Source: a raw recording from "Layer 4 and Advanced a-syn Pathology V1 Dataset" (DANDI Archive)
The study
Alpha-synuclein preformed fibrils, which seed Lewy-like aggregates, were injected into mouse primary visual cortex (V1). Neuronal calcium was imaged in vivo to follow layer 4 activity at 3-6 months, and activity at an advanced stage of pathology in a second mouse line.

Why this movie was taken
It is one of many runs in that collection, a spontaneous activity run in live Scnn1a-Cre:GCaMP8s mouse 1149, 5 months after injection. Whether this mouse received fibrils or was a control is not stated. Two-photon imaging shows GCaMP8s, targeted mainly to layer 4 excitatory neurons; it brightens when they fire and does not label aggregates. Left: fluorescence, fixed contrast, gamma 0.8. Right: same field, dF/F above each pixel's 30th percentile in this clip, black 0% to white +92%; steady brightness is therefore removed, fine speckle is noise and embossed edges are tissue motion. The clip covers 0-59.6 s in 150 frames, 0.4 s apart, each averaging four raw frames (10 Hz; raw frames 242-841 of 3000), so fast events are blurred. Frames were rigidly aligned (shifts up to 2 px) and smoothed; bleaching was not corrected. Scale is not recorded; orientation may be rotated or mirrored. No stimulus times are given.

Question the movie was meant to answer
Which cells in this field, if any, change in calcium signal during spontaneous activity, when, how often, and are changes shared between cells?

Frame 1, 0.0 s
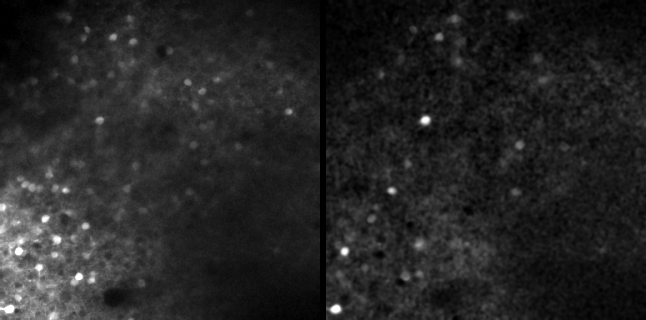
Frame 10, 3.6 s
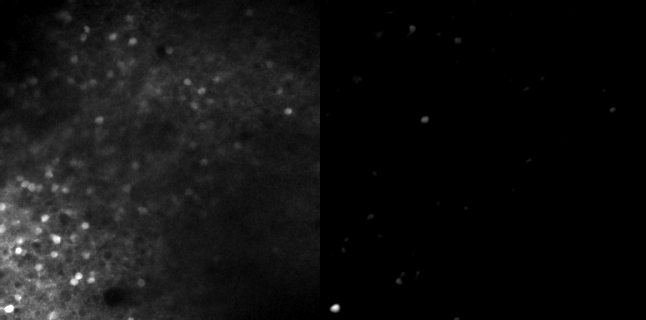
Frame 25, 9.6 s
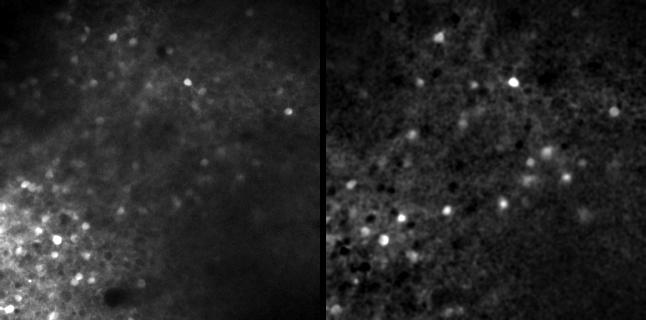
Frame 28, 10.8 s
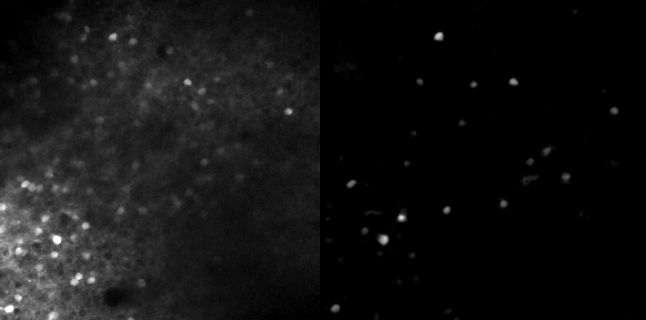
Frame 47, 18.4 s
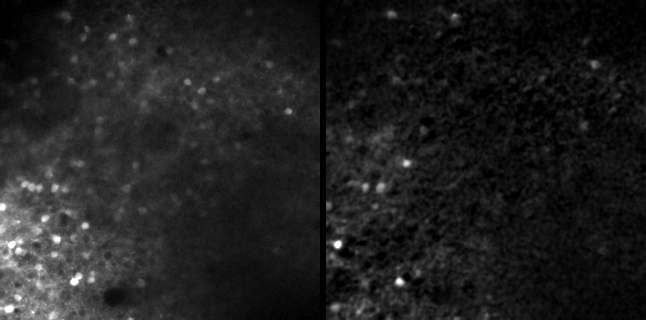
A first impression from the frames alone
A patch-margin pair that appears to be raised together repeatedly, not only at the start and end. Seen: the two somata are strong together at 0.0 s, still modestly raised at 1.6 s, and strongest together at 59.6 s. The close-ups also show both weakly raised at 32.0-32.8, 35.6 and 56.0 s. The patch cell is also up without a clear partner at 28.4, 44.0 and 51.6 s, so the coupling is partial. Inference: they may share an input or belong to one ensemble. This strengthens the earlier low-confidence bookend observation. Weak coincidences could still come from chance, focus or the shared neuropil signal.

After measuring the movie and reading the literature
Two distant neurons repeatedly brighten together
In one minute of spontaneous activity in mouse visual cortex, all 8 brightenings of one nerve cell overlapped brightenings of a second, while only 7 of the second cell's 14 were shared, an ordinary pattern of partly shared activity whose cause was not tested.

The decisive tests could not be run: coincidence over all 3000 raw frames, a direct focus measure, behaviour, and stimulation of one cell. What follows concerns one pair in one minute.

The pair is A, in the bright patch at (18,251), and B, at its margin at (65,190), about 77 pixels apart. The joint rises at 0, 32.0-32.8, 35.6, 56.0 and 59.6 s are there, and the reader missed 24.8, 26.4 and 51.2-51.6 s. B is up at 51.6 s, so A is not alone; at 44.0 s neither cell stands out; 28.4 s is A alone. Counted as episodes, 8 of 8 B episodes overlap A, but only 7 of 14 A episodes overlap B. Joint frames exceed circular shifts (20 against 6.8, p=0.007; 14 against 6.5, p=0.012 at 24-59.2 s), although A is up in 40 of 89 late frames. The relation is partial and asymmetric.

How special is it? Over the whole clip the two are each other's best partner of 250 sites (r=0.67), but this depends on the ends that selected them. Without the ends r is 0.29, reached by 8.7% of pairs. On unsaturated left-panel pixels 13 of 58,672 pairs reach its 0.59 at 24-59.2 s, but 2.3% reach its 0.34 after 36 s. At 4.8-24 s there is none. A's rim barely rises at 35.6, 51.6 and 56.0 s, so A's part there rests on the right panel.

Could processing have made it? Excerpting made the "bookends": the clip is 600 of 3000 frames and the last event is cut at one displayed frame. The percentile baseline and zero clipping inflate right-panel correlation to 0.86. Averaging four raw frames hides order within 0.4 s but should not create rises confined to two somata. Global brightness steps are not enough: 7 of 7 others did not reproduce the final jump, and 109 sham sites reached at most 0.40.

The best reading is shared spontaneous drive (about 65%, inference), with slow arousal and hindsight selection as rivals. Common input, connection, ensemble identity and synuclein are untested; treatment is not stated.

It is ordinary. In 4 of 4 other movies 42 to 236 pairs reach r=0.59 on the left-panel measure; on the high-passed right-panel measure only 1 of 4 exceeds this pair's 0.84. The nearest paper opened, PMC8376248, describes spontaneous co-active ensembles in mouse visual cortex. Only this particular layer 4-line pair is new, and no source paper was found.

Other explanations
1. Shared slow state (arousal or movement lifting many cells late in the clip), about 15-20% as the main cause. For: both cells are low at 6-22 s and higher after 24 s, and A is up in 40 of 89 late frames. Against: coincidence within 24-59.2 s still exceeds shifts (14 against 6.5, p 0.012) and survives population components. No running or pupil data. It would itself be a form of shared drive.
2. Chance plus hindsight selection, about 12%. For: residual r=0.29 without the ends is reached by 8.7% of pairs; 3-5% of pairs match it in unclipped right-panel frames, 0.68-0.80; 0.34 after 36 s by 2.3%. Against: surrogate tests and 8 of 8 B episodes.
3. Focus or neuropil artefact, about 5% for the whole effect. For: whole-field brightness swings by 20%; the last event rides on a global step; z not measured. Against: regressions, sham sites, 7 of 7 other steps; patch x-y shifts at most 0.5 px.
4. Display clipping inflates the annulus-subtracted right-panel r (0.86); unclipped frames give 0.68 without ends, the left panel 0.53-0.59.

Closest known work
Nearest: PMC8376248 (opened at passages): spontaneous co-active ensembles in mouse visual cortex, pairs tested against circular-shift surrogates. Same: coincidence beyond chance in spontaneous two-photon data. Differs: layer 2/3, repeated sessions, no fibril model. Left as new: only this particular pair in a layer 4-targeted line, which is not a new kind of result.
PMC4338011 (opened at passages): neuropil-corrected spontaneous pairwise correlations in mouse V1, mean r 0.023 awake, higher for nearby cells. Same measure; differs in dye, layer 2/3 and population averages.
PMC8643497 (opened at passages): striatal fibril mice, S1 layer 2/3; pairwise correlation no different at rest, raised during whisking. Same kind of measure and pathology model; different area, layer and injection site, and our mouse's treatment is unknown.
PMC6658836 (not opened; search abstract opening only): patch-clamp of adjacent rat S1 neurons under anaesthesia; title reports absence of repetitive correlation patterns.

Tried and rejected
Matching the field in three other clips by registration with rotations and mirrors: no clear match; no positive control for different depth or magnification. Raw soma correlation: rejected, inflated by slow state and neuropil. Right-panel annulus-subtracted r of 0.86: rejected, inflated by zero clipping. Left-panel core of A: rejected, 59% of core pixel-frames saturated; unsaturated rim used. Residual threshold crossings: 4 to 6 hits against 0.8 to 3.0 expected, and 3 hits at the highest threshold, p 0.007-0.021, end events included. Strict onset detection found only 2 onsets in A and 3 in B, 1 shared, at 59.6 s: this does not support repeated sharp co-firing. At 35.6, 51.6 and 56.0 s A's rim residual is only -0.2, 0.2 and 0.9 z, so A's part in those weaker joint rises rests on the right panel. Spliced loop or duplicates: none, frames 1 and 150 differ. My first draft said every other movie holds pairs at least as correlated by the right-panel measure; that was wrong and is replaced by the a check counts.

